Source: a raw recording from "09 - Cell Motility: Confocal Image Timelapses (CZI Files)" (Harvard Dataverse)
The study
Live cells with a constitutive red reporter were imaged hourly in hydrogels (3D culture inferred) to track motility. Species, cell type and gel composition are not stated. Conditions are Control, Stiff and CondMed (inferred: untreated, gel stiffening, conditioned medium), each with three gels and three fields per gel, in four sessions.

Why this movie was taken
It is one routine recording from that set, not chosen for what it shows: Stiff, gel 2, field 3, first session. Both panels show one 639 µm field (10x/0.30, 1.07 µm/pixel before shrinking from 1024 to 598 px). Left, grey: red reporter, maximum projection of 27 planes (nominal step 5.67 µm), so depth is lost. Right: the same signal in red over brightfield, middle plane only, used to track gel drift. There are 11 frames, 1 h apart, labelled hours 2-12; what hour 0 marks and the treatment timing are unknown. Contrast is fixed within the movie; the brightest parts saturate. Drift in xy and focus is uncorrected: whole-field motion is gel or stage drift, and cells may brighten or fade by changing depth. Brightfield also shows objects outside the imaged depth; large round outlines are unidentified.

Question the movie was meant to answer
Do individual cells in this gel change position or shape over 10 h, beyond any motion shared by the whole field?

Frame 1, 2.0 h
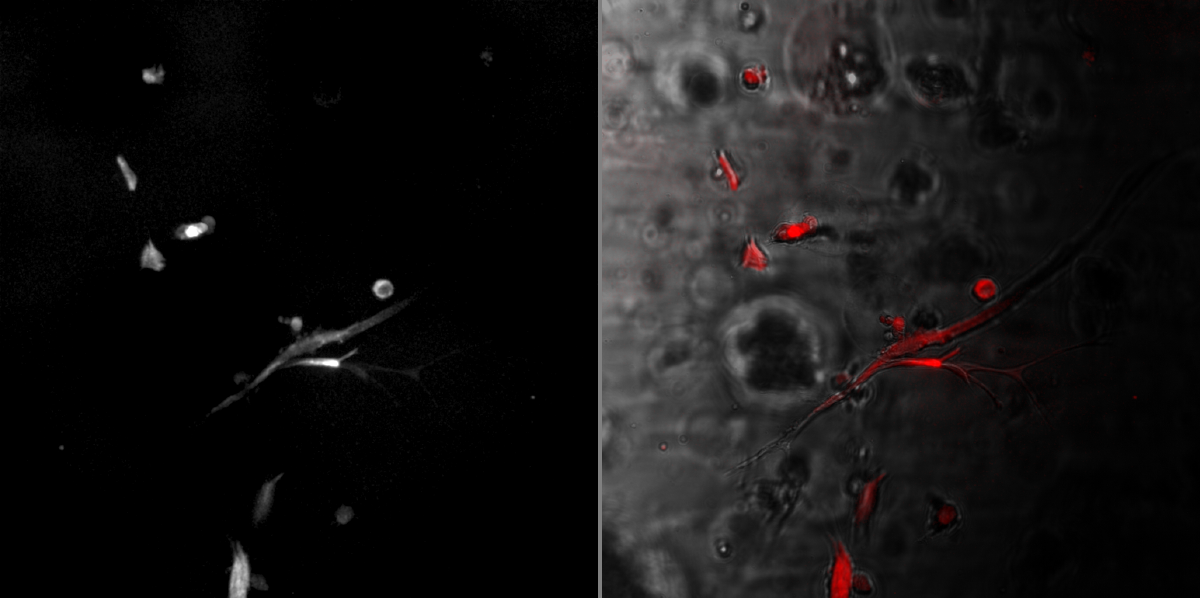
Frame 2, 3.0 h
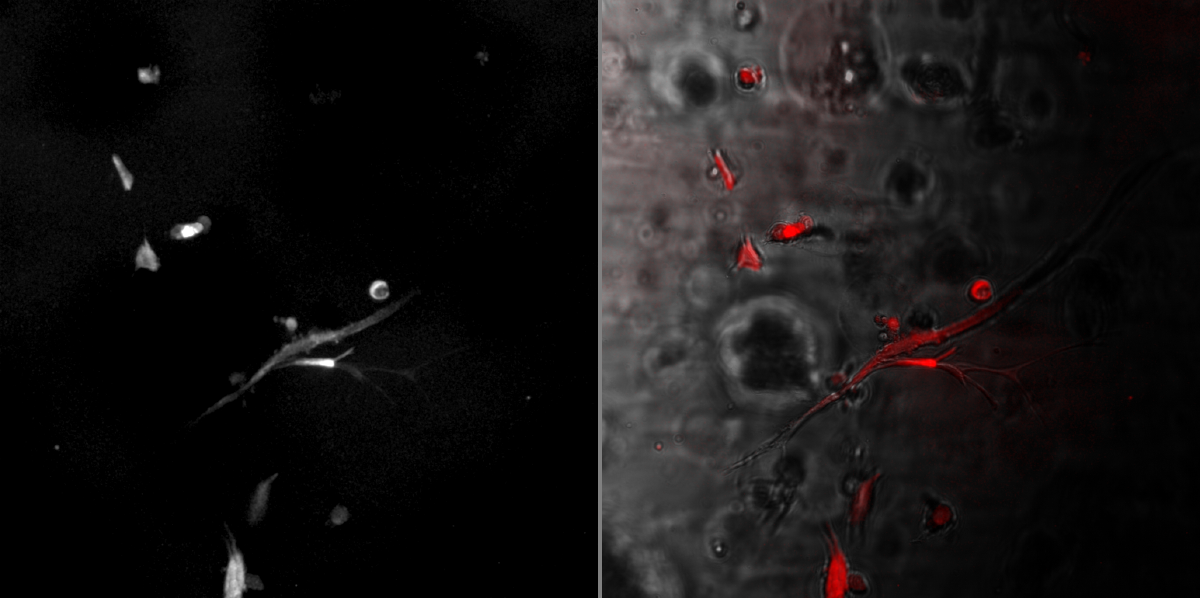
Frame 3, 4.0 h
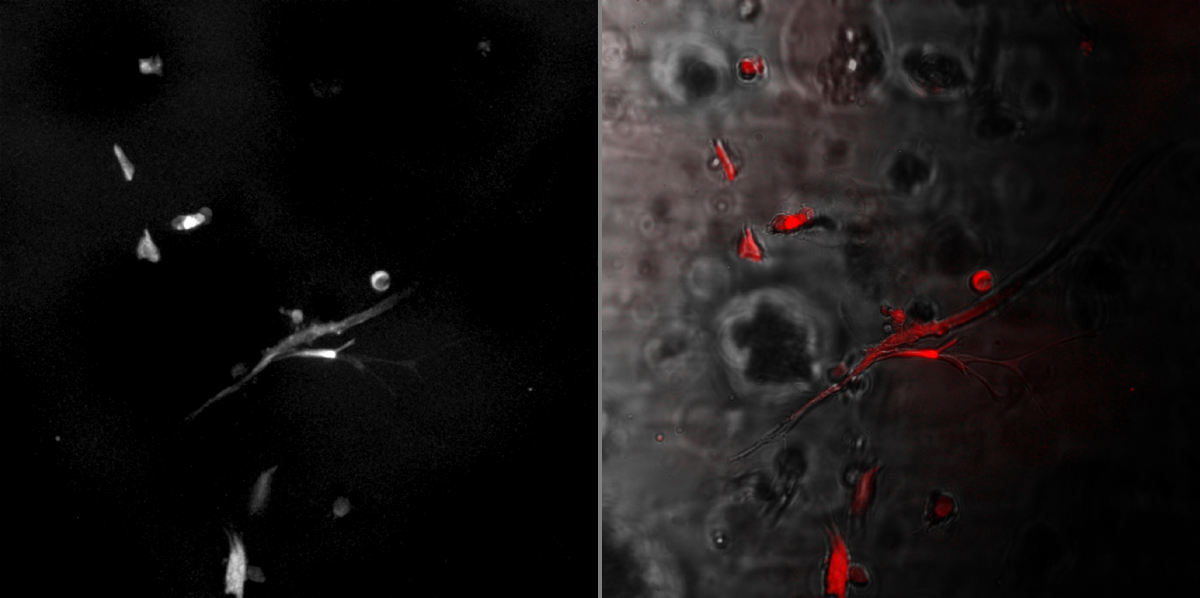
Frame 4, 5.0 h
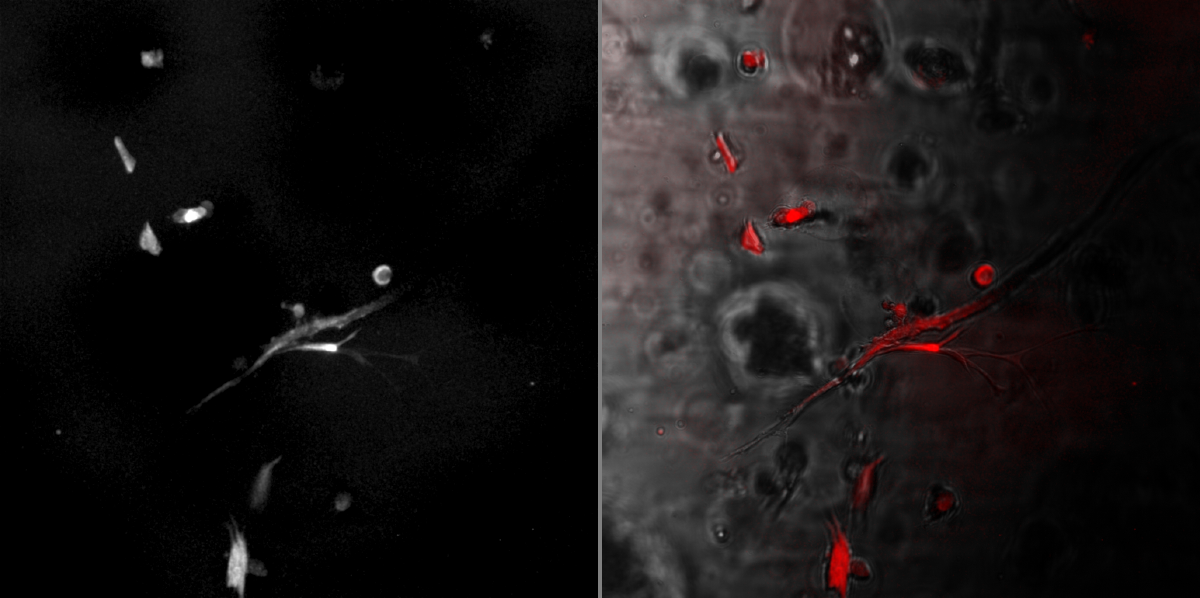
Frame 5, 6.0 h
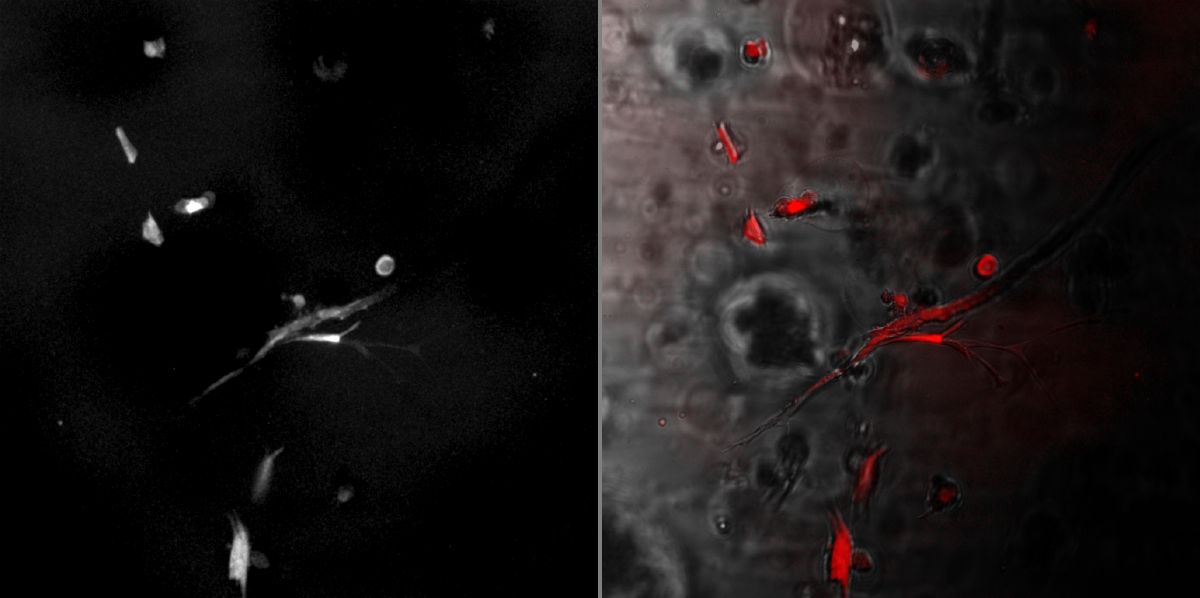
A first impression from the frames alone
Cells that show reporter in the middle plane later lose it from the whole-stack projection, which small depth drift cannot easily explain. Seen: the round cell beside the pair and the bottom cell carry clear reporter in the middle-plane overlay in early hours, then fade to a trace in the 27-plane projection by 12 h. The round cell keeps a brightfield outline, and the wedge and pair stay fairly sharp. Background: 27 planes at a nominal 5.67 µm span roughly 150 µm, so a mid-stack cell would need to move tens of µm in depth to leave. Inference: unless the real step is smaller or the overlay collects a thick section, my notes leaned too readily on depth drift. Real reporter loss by leakage, quenching or death would then become the better reading for some cells. Neighbours that brighten argue against uniform bleaching.

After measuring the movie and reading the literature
Fading cells most likely drift out of view
Five cells in this gel lose their red signal over ten hours, but five others brighten or appear in the same hours while the transmitted-light picture steadily changes focus, so the fading cells are most likely sliding out of the imaged depth rather than losing their reporter.

What could not be tested comes first: without the raw stacks nobody can see whether a fading cell's peak moves to an end plane. The cause below is inferred.

What is seen is clear. Of 15 segmented objects, five fade to about 2% or less of their peak, five gain and five persist. The round, bottom, compact and lower-right cells named by the first reader are among the five that fade; the round cell keeps its brightfield outline.

The reader's argument against depth drift rests on a misreading. The red overlay is not a middle plane but the same whole-stack projection as the left panel, in all 11 frames. A fading cell may have begun near an end of the stack, and then a modest drift removes it.

Several measurements favour shared drift. Losses are matched by gains, which leakage or death cannot produce. Brightfield correlation with the first frame falls steadily to 0.21 in exactly the two of six movies that lose cells; in the other four, none of 24 classifiable objects is lost. One of those moves sideways nearly as far, so sideways drift alone is not the cause. In this movie the brightfield changes as much around persisting cells as around lost ones, and more still between cells, so it is a property of the field and not of dying cells. In a Control movie, one abrupt brightfield change coincides with two cells suddenly appearing: a focus step alone seems able to switch cells on. Finally, three of four measurable lost cells shrink to part of their area, more than simulated dimming predicts, and seven of eight do so in the second fading movie.

Some evidence goes the other way. The bottom cell and one partly fading neighbour dim almost uniformly, and an object at the frame edge of a stable movie also appears to shrink. The round cell is bright until 8 h and at 6% three hours later, with an indecisive area test at 11 h. Real reporter loss in a single cell is not excluded.

Losing five of 13 initially visible objects suggests drift of about a third of the stack, some 50 µm at the nominal step, close to the 46 µm sideways drift (inference). A brightness drop of about 20% at 9-10 h in this and four other movies adds a small common fade.

Projecting the stack could have produced the whole effect: it hides depth, so leaving the stack looks like loss. The record warns of exactly this, and focus drift is a recognised nuisance (PMC11355451). No source paper was found. This is an ordinary imaging artefact in two of six movies; nothing is claimed about stiff gels.

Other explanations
Reporter loss by leakage, quenching or death: for, staggered fading, outline retained, near-uniform dimming of the bottom cell and (194,227); against, losses only in the 2 of 6 movies with steady focus change, 5 matched gains, partial residual shapes in 3 of 4 measurable cells. About 7% as the main cause; not excluded for any single cell.
Photobleaching or a laser step: a shared fall of about 20% at 10 h is real, but the wedge is flat and 5 objects rise. Under 1% as main cause.
Active migration out of depth, or retraction: brightfield bodies and the dark strand stay in place. About 2%. The long cell's signal recedes from its right end; retraction of that arm along the strand is not excluded.
Display clipping: the projection display has an unknown black point; simulated offsets explain the faintest frames only.

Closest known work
PMC11355451 (opened, passages only): time-lapse of cells with shared lateral drift corrected by registration, and focus drift named as vertical displacement, prevented by refocusing before each observation. Same: focus drift as a known technical motion. Differs: no gel stack; the passages read do not describe cells leaving a projection.
PMC6946139 (opened, passages only): drift of hydrogel time-lapses corrected with beads. Same: gel and stage drift. Differs: light-sheet with fiducials.
PMC5943362 (not opened; abstract only): focus maintenance in brightfield time-lapse of yeast.
PMC9980292 (opened): different authors, not the source.
Nothing biological is left as new.

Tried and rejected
Middle-plane premise: rejected by panel correlation. Uniform bleaching: rejected by flat and rising neighbours. Uniform in-place dimming: rejected for the compact and lower-right cells, weaker for round and bottom cells. Sideways drift as cause: Stiff Gel3 Image1 moves about 40 px and loses 0 of 7 classifiable cells. Local defocus confined to lost cells: not found. Discarded values: bottom cell at 12 h (jumped 47 px to a neighbour); two CondMed area ratios (8.11, 3.68) taken as contaminated because area rose several-fold, cause not checked. Checks failed on script errors and were rerun as 11 and 25.

